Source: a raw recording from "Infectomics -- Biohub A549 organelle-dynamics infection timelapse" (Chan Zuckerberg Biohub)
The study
Live A549 human lung adenocarcinoma cells carrying fluorescent reporters were imaged in 3D over time on Mantis, a combined label-free and light-sheet microscope. With this marker pair, 81 fields were filmed in each of three conditions: uninfected, dengue virus (MOI 5) and Zika virus (MOI 5).

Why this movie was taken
It is one of the 81 Zika fields, part of a systematic collection and not chosen for what it shows; it may be uneventful. Left: fluorescence, green = CAAX-mScarlet (plasma membrane), magenta = H2B-IFP (nucleus). Right: label-free phase of the same field, one plane. No channel reports which cells are infected. There are 11 frames, 120 min apart, from 5 to 25 h after infection (taking the archive's 'hours post perturbation' as the first frame); 0.260 µm per pixel. Virus was added before filming began. Fluorescence is a projection that may not span the cells' whole depth, shown with gamma 0.7 and fixed contrast; the brightest parts can saturate. Bleaching, drift and focus are uncorrected. Fields of one well can overlap.

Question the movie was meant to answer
What, if anything, changes in cell shape, membrane, nuclei, cell number and phase texture between 5 and 25 h after Zika virus was added?

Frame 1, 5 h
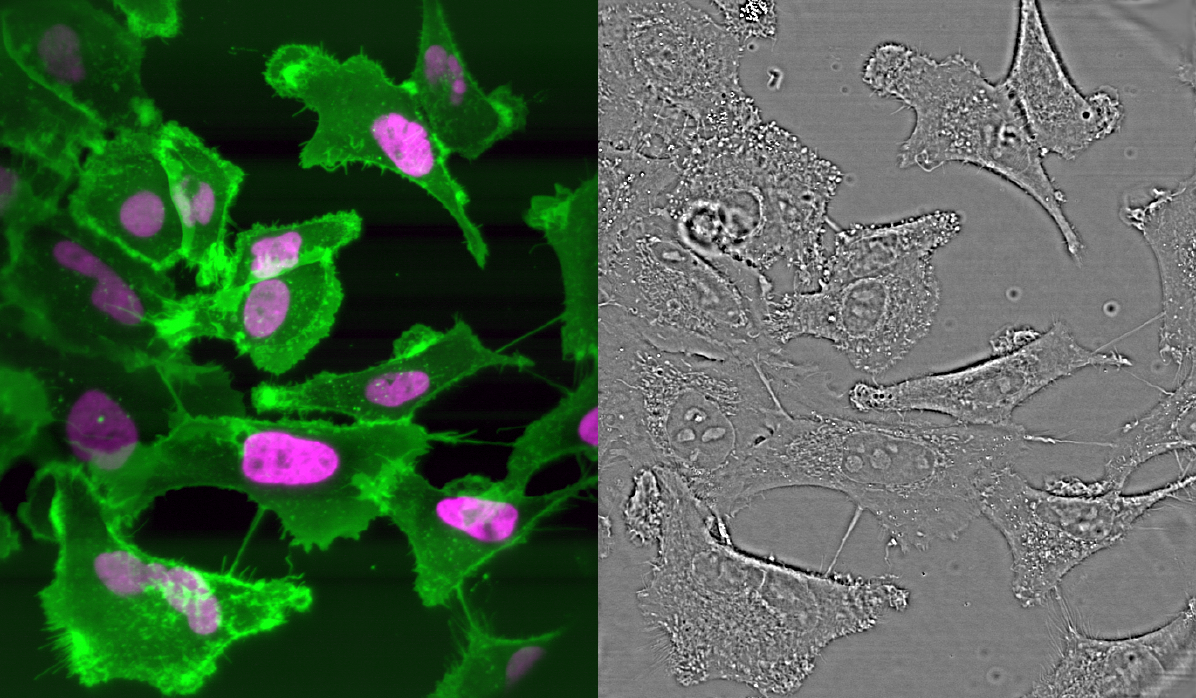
These are A549 lung carcinoma cells, an epithelial line that spreads, crawls and divides on the substrate. CAAX-mScarlet is anchored by its lipid tail to the inner face of the plasma membrane, so it traces ruffles, protrusions and some internalised membrane. H2B-IFP sits in nucleosomes and reports chromatin. In other work, Zika enters by endocytosis and copies its RNA in pockets of remodelled ER near the nucleus; in A549 cells at MOI 1, viral replication and translation surged at 12 to 16 h and titre rose sharply from 16 h (PMC8265652). The film therefore asks whether that hidden cycle alters cell shape, chromatin, survival or cytoplasmic texture.

At 5 h the cells look healthy and motile. They are well spread, with brightly labelled ruffles at their edges, fine filopodia and retraction fibres, and thin membrane strands bridging some gaps. Small CAAX puncta inside are probably endosomes; one bright spot lies on the mid-left nucleus. All visible nuclei appear to be in interphase, with nucleoli that exclude H2B and stand out in phase. Most are smooth ovals, but the large lower cell has a paired or strongly lobed nucleus and an elongated one at the left has a waist; uninfected A549 fields also contain lobed nuclei, so this is not a viral sign. One cell in the upper-left cluster has large, refractile round structures beside its nucleus, perhaps vacuoles or an overlying dying cell. At this early stage, they cannot be assigned to Zika.

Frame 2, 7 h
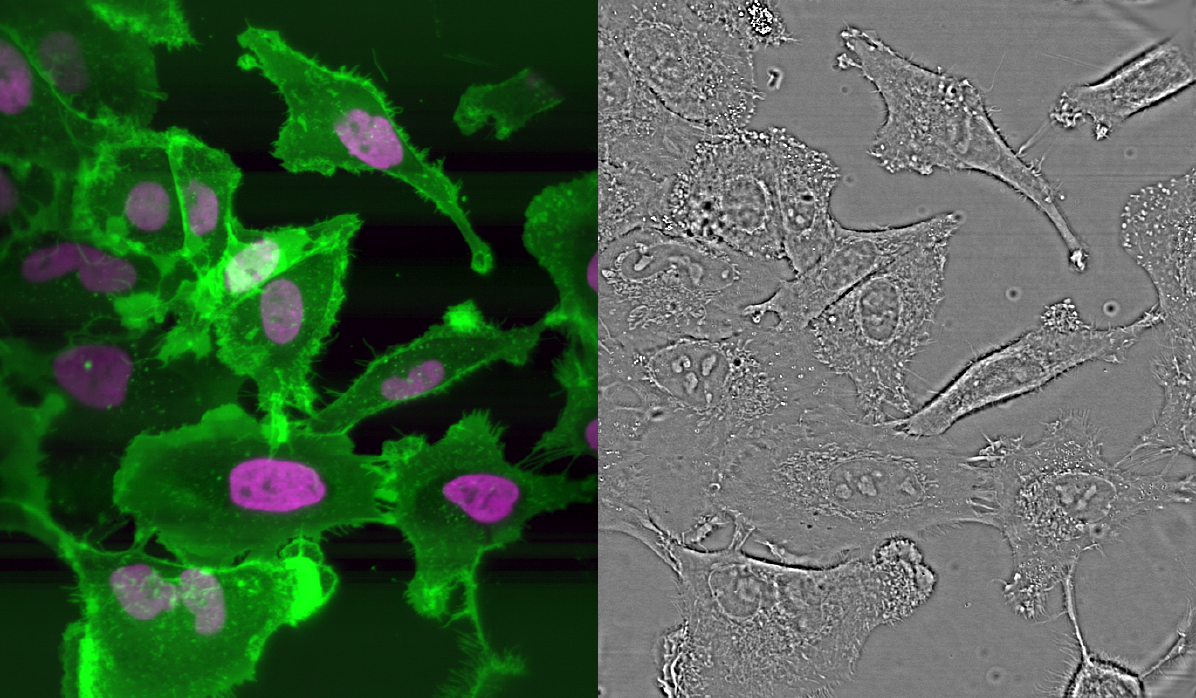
The cells are still crawling and remodelling their contacts, with no mitosis or death apparent. The large central cell has changed which edges it protrudes: its right-hand lamella has withdrawn, leaving finger-like CAAX bridges to the neighbour there, while the tapering process it had laid over the mid-left cell's nucleus has pulled back and become a broad, smooth lamella, probably rebuilt by Arp2/3-based actin assembly. The upper-right pair has separated, leaving a thin strand, and the departing cell has become narrow and strongly outlined in phase. The lower-right cell has also drawn in, trailing long tethers. The large lower cell has gathered a dense, CAAX-rich ruffle at one tip, perhaps folding membrane for macropinocytosis.

Nuclei remain in interphase; the spindle-shaped cell's nucleus is now indented, which could be mechanical deformation or rotation. The refractile bodies in the upper-left cell have given way to smaller dark granules, favouring changing vacuoles or engulfed debris, although focus could contribute. This is ordinary A549 motility; nothing here points specifically to Zika.

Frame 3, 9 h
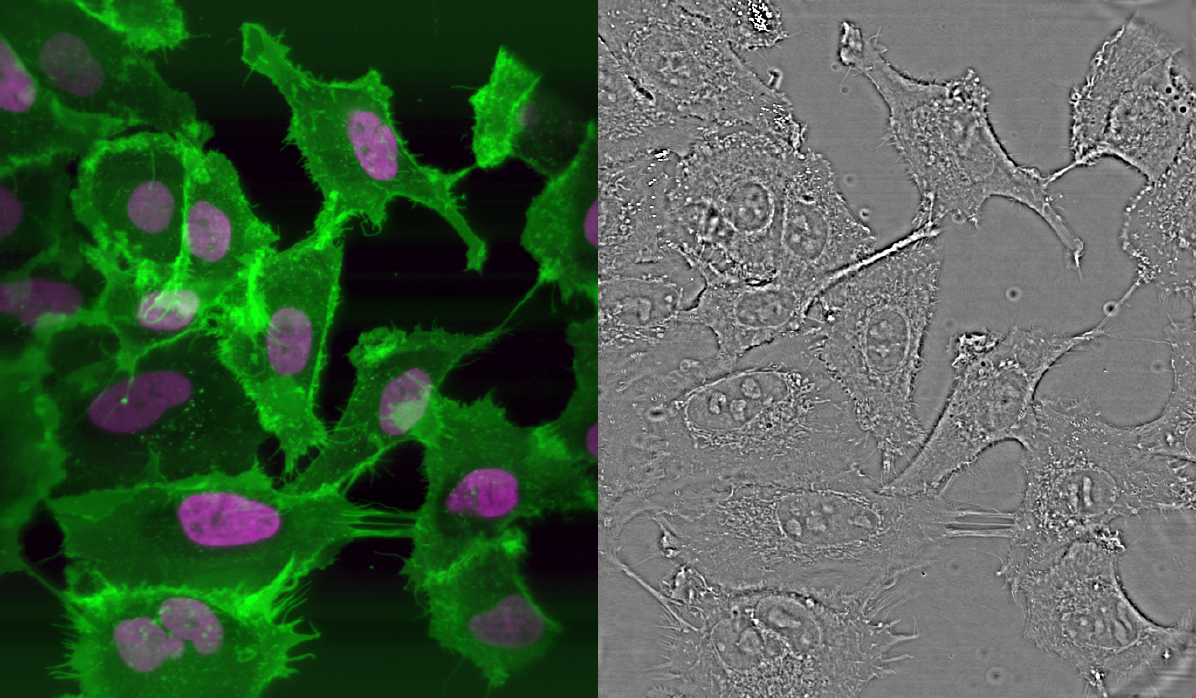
The cells are still migrating, and they pull on one another as they go. The large central cell has continued to the left, drawing its short bridges to the right-hand neighbour into long, parallel CAAX-lined tethers. These are probably retraction fibres still held by adhesions while the cell body contracts away. The spindle-shaped cell has shortened and broadened, and its indented nucleus is now a smooth oval, which favours reversible mechanical deformation or rotation over nuclear damage. The CAAX-rich patch across that nucleus is probably overlapping membrane, perhaps from the neighbour now touching it.

The lower cell has lost its dense ruffle and left a fan of fibres at that edge, so the ruffle was transient. The narrow upper-right cell has respread, and a cell from the lower edge has spread into the field; this is migration, not division. CAAX puncta beside the mid-left nucleus are more conspicuous, perhaps clustered endosomes, but focus could contribute. No visible nucleus is mitotic or fragmented, and nothing yet points specifically to Zika.

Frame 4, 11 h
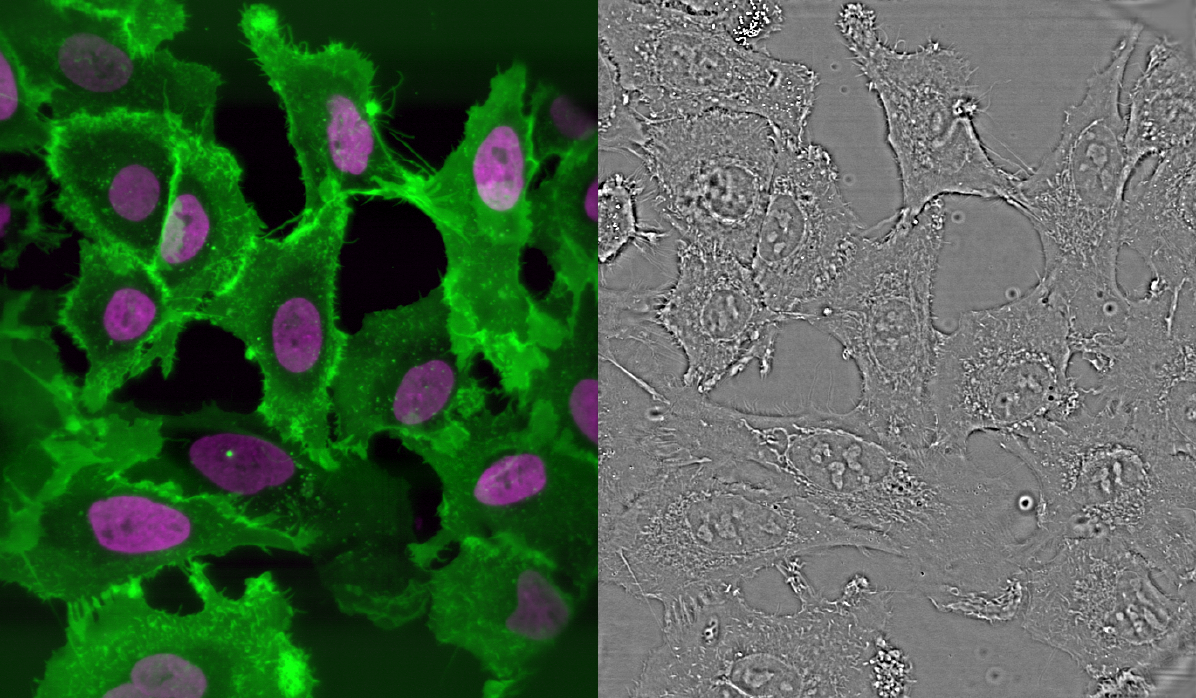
The cells are closing their gaps by migrating, and they open new ones where they leave. The large, dim mid-left cell has crawled rightward, taking its nucleus with it. It now lies above the large central cell, spreads a thin, weakly labelled lamella ahead, and leaves bare substrate behind. The central cell has kept moving left and its parallel tethers are gone, so its adhesions probably released. The formerly spindle-shaped cell has flattened into a broad fan. The CAAX patch over its nucleus has nearly disappeared, supporting overlapping membrane rather than a nuclear change.

The upper cell has withdrawn its long tail and now meets a right-hand neighbour through bundled, CAAX-lined fibres. At the left edge, a cell has contracted into a ragged, refractile body. This could be detachment, early death or pre-mitotic rounding, but its nucleus is mostly out of view.

Other visible nuclei remain in interphase. Vacuole-like bodies persist in one upper-left cell, now across its nucleus in phase, but they were present at 5 h and cannot be assigned to Zika.

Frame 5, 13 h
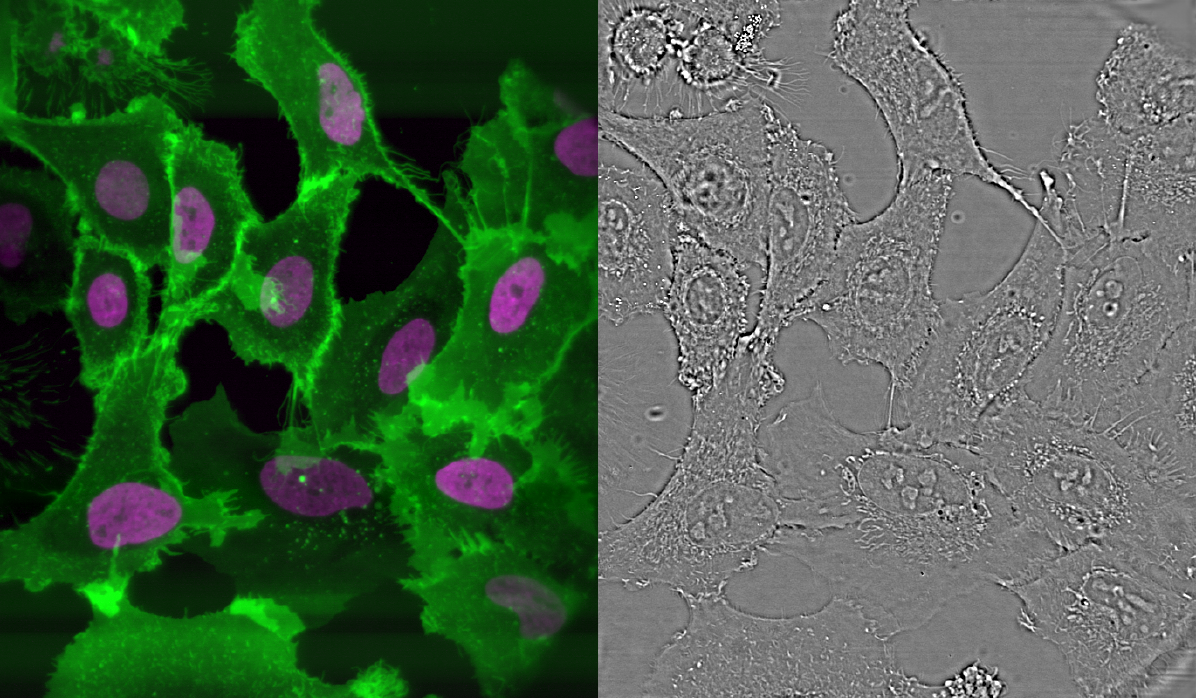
One cell has divided, the first division caught here. In the upper-left corner, where a flat interphase cell lay at 11 h, two rounded cells now sit side by side, each with a small H2B mass, amid a shared halo of retraction fibres. That arrangement fits telophase or cytokinesis better than two dying cells, so at least this cell can still complete chromosome segregation, though its infection status is unknown. Its weak H2B probably reflects rounded cells rising beyond the projected depth.

At the left edge, a spread cell with a nucleus occupies the place of the ragged body, making death there less likely, though another cell could have moved in.

Migration continues: the bright-nucleated upper-right cell has crawled downward, trailing long fibres, while the lower-left cell has drawn in and elongated toward the cluster above. New CAAX patches across three nuclei look like neighbours' overlapping lamellae. Other visible nuclei remain in interphase, with no Zika-specific change apparent.

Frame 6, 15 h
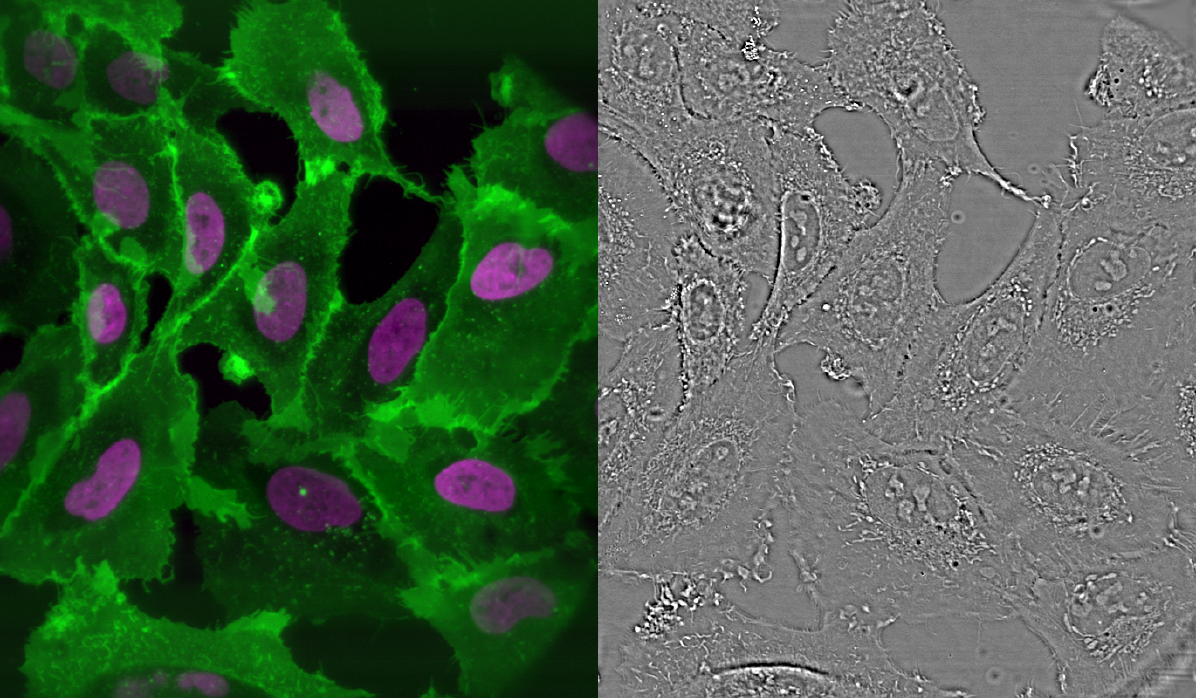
The division in the upper-left corner has gone to completion. Where two rounded cells sat at 13 h, two flat cells now each carry a smooth interphase nucleus, which supports the telophase reading and shows that both daughters re-adhered and survived at least this far.

The remaining cells are filling the open substrate. The elongated lower-left cell has spread into a wide sheet, probably by actin-driven lamellar growth, and its oval nucleus is now kidney-shaped, more likely bent by the cytoskeleton than damaged. Another cell has moved into the gap beside it from the left edge. The bright-nucleated upper-right cell's nucleus is similarly notched.

Compact CAAX-rich knobs now project into two gaps, and the bottom cell has a ragged, refractile corner. These are probably folding ruffles, though blebs or debris are possible. A CAAX spot has stayed with the central lower cell's nucleus, perhaps a membrane infolding or vesicle against it. None of this is specific to Zika.

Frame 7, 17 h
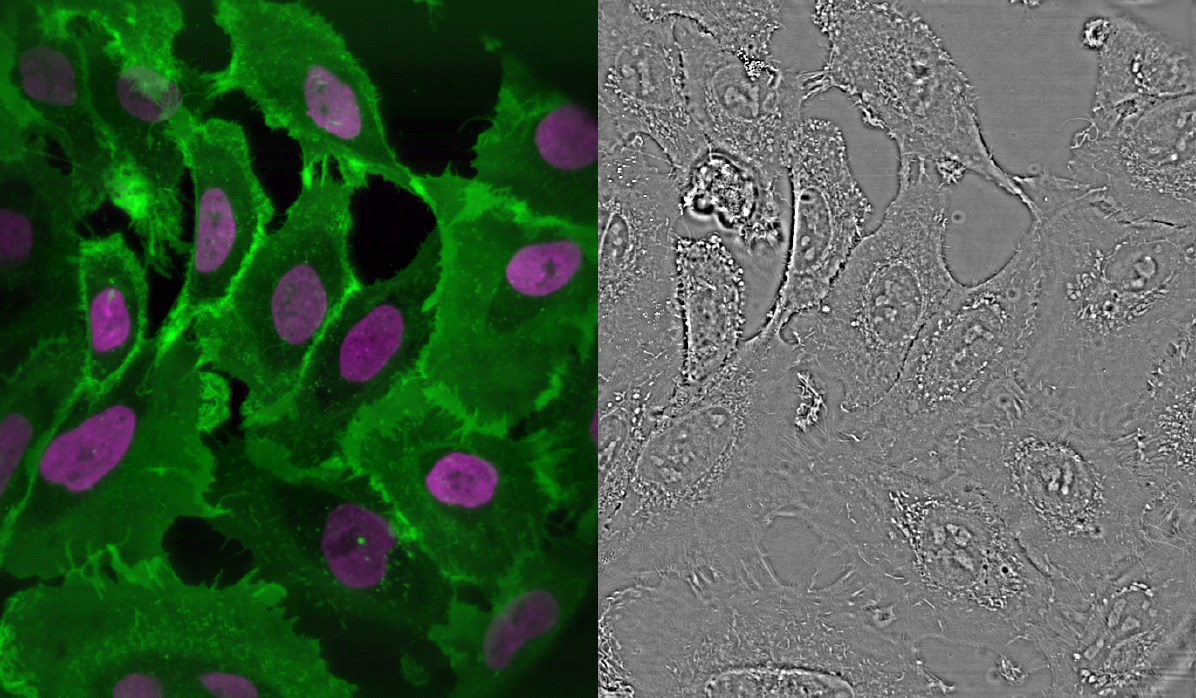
The cell in the upper-left cluster that has carried vacuole-like bodies since 5 h has lost its spread shape. It has contracted into a lumpy, strongly refractile mass with frayed, CAAX-rich fibres still gripping the substrate, and bare gaps have opened around it. Its H2B signal has lost its nuclear outline and faded to a faint haze over the mass. The lobed texture favours blebbing and early death, but pre-mitotic rounding remains possible: a rounded cell can lift most of its chromatin above the imaged depth, as the dividing cell probably did at 13 h. Because its vacuole-like bodies were there at 5 h, this collapse cannot be pinned on Zika.

The other cells look healthy. The kidney-shaped nucleus at lower left is a smooth oval again, supporting reversible bending. The compact knobs have dispersed or unfolded into a frilled membrane edge, and the bottom cell has replaced its ragged corner with a broad lamella, so folding ruffles fit better than debris. The CAAX spot has travelled with its nucleus, favouring a stable physical association.

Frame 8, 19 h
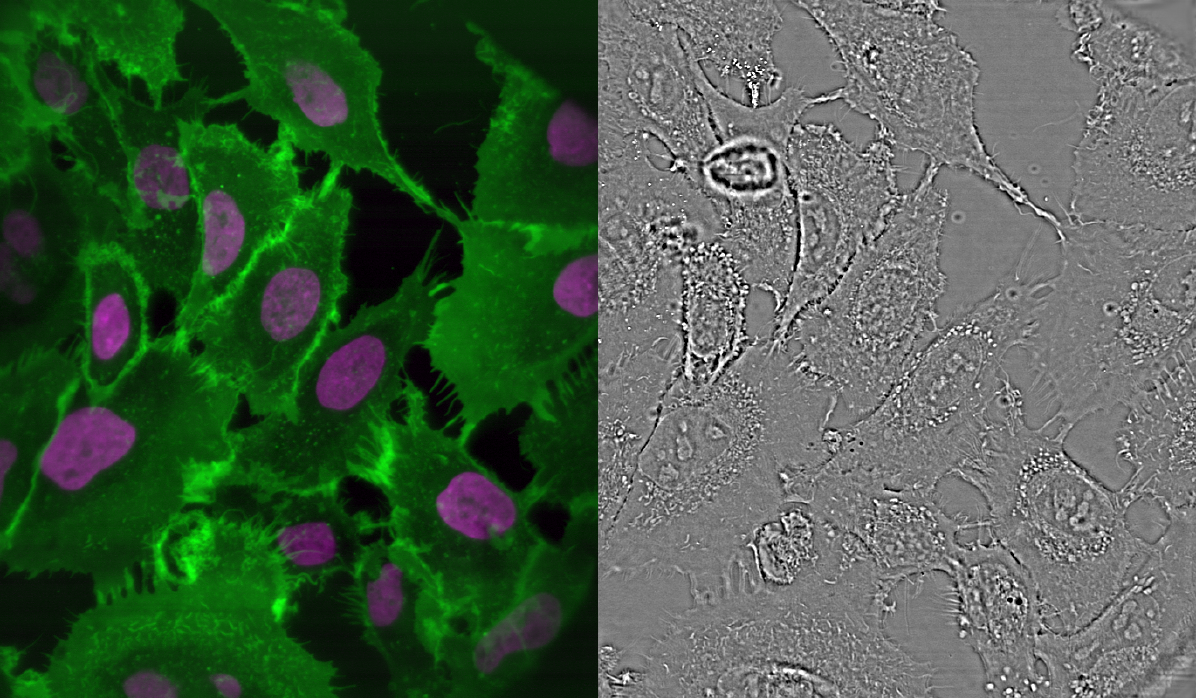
The central lower cell has almost certainly divided between frames. Its single large nucleus is replaced by two smaller, smooth interphase nuclei in separate, already spreading cells, so rounding, chromosome segregation and re-adhesion probably all fitted within two hours. The nucleus-associated CAAX spot is in neither daughter, perhaps because mitotic nuclear envelope breakdown dispersed it. This cell could still cycle at this stage, but its infection status is unknown.

The collapsed upper-left cell has not respread or produced obvious daughters. A smooth, compact refractile body remains, now lying over the nucleus of a neighbour that seems to have crawled down into the gap. This favours death or detachment over mitosis without proving it.

Elsewhere, cells pull apart at the right, leaving tethers, and a frilled CAAX-rich body, perhaps a ruffle or debris, sits against the bottom cell. Perinuclear granules look crisper in several cells; they may be lipid droplets or lysosomes, but focus could explain this, and nothing ties it to Zika.

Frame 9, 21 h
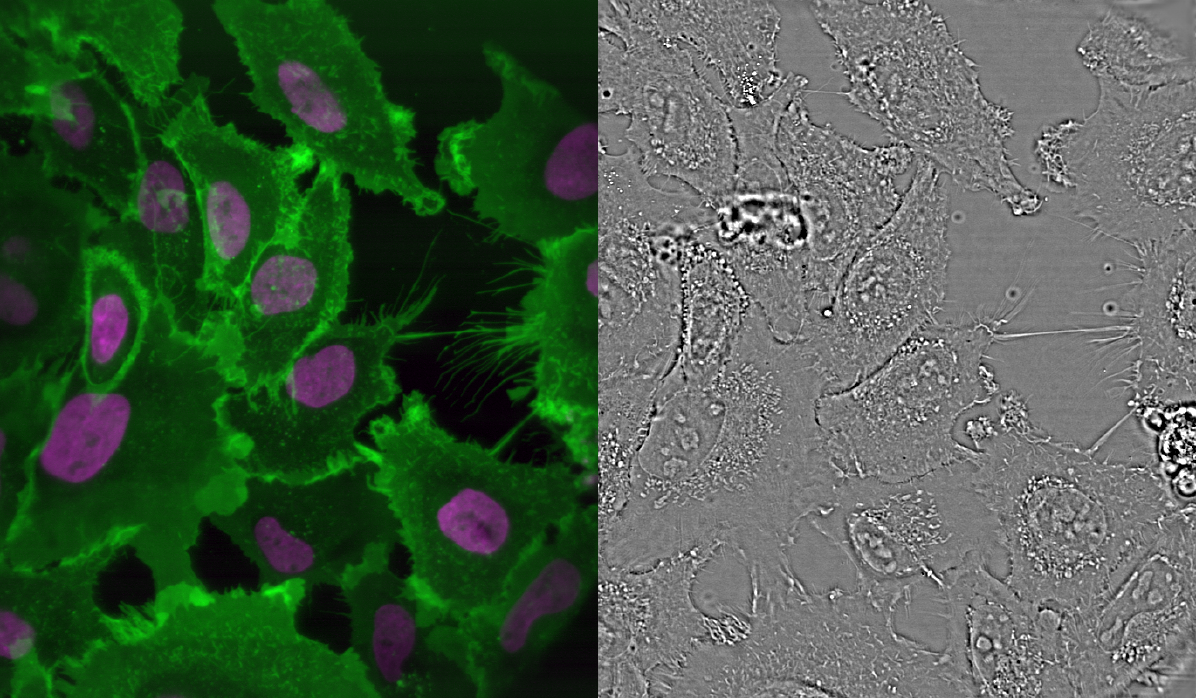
The right-hand cells are breaking contact with the central group and withdrawing, probably because actomyosin contraction has overcome their adhesions. The broad right-hand cell has pulled its edge back, leaving a dense comb of CAAX-lined retraction fibres and a few taut tethers across newly bare substrate. The upper cell has lost its long tail, now ending in a short, ruffled tip, and the cell opposite has also drawn back from that junction.

A dying cell has appeared at the right edge: a lobed, strongly refractile cluster, with CAAX-rich membrane around it and several small, separate H2B fragments instead of one nucleus. Blebbed membrane with broken-up chromatin fits apoptosis better than a rounded mitotic cell, though whether it died there or drifted in, and whether it was infected, cannot be told.

The collapsed upper-left body has shifted, changed from a smooth oval to a ragged, refractile mass, and still shows no clear H2B of its own; loosely attached remains of a dead cell now seem most likely. The frilled body beside the bottom cell is gone, consistent with a transient ruffle. The presumed daughters remain spread, with interphase nuclei. Perinuclear granules persist without a clear field-wide change, so nothing here is specific to Zika.

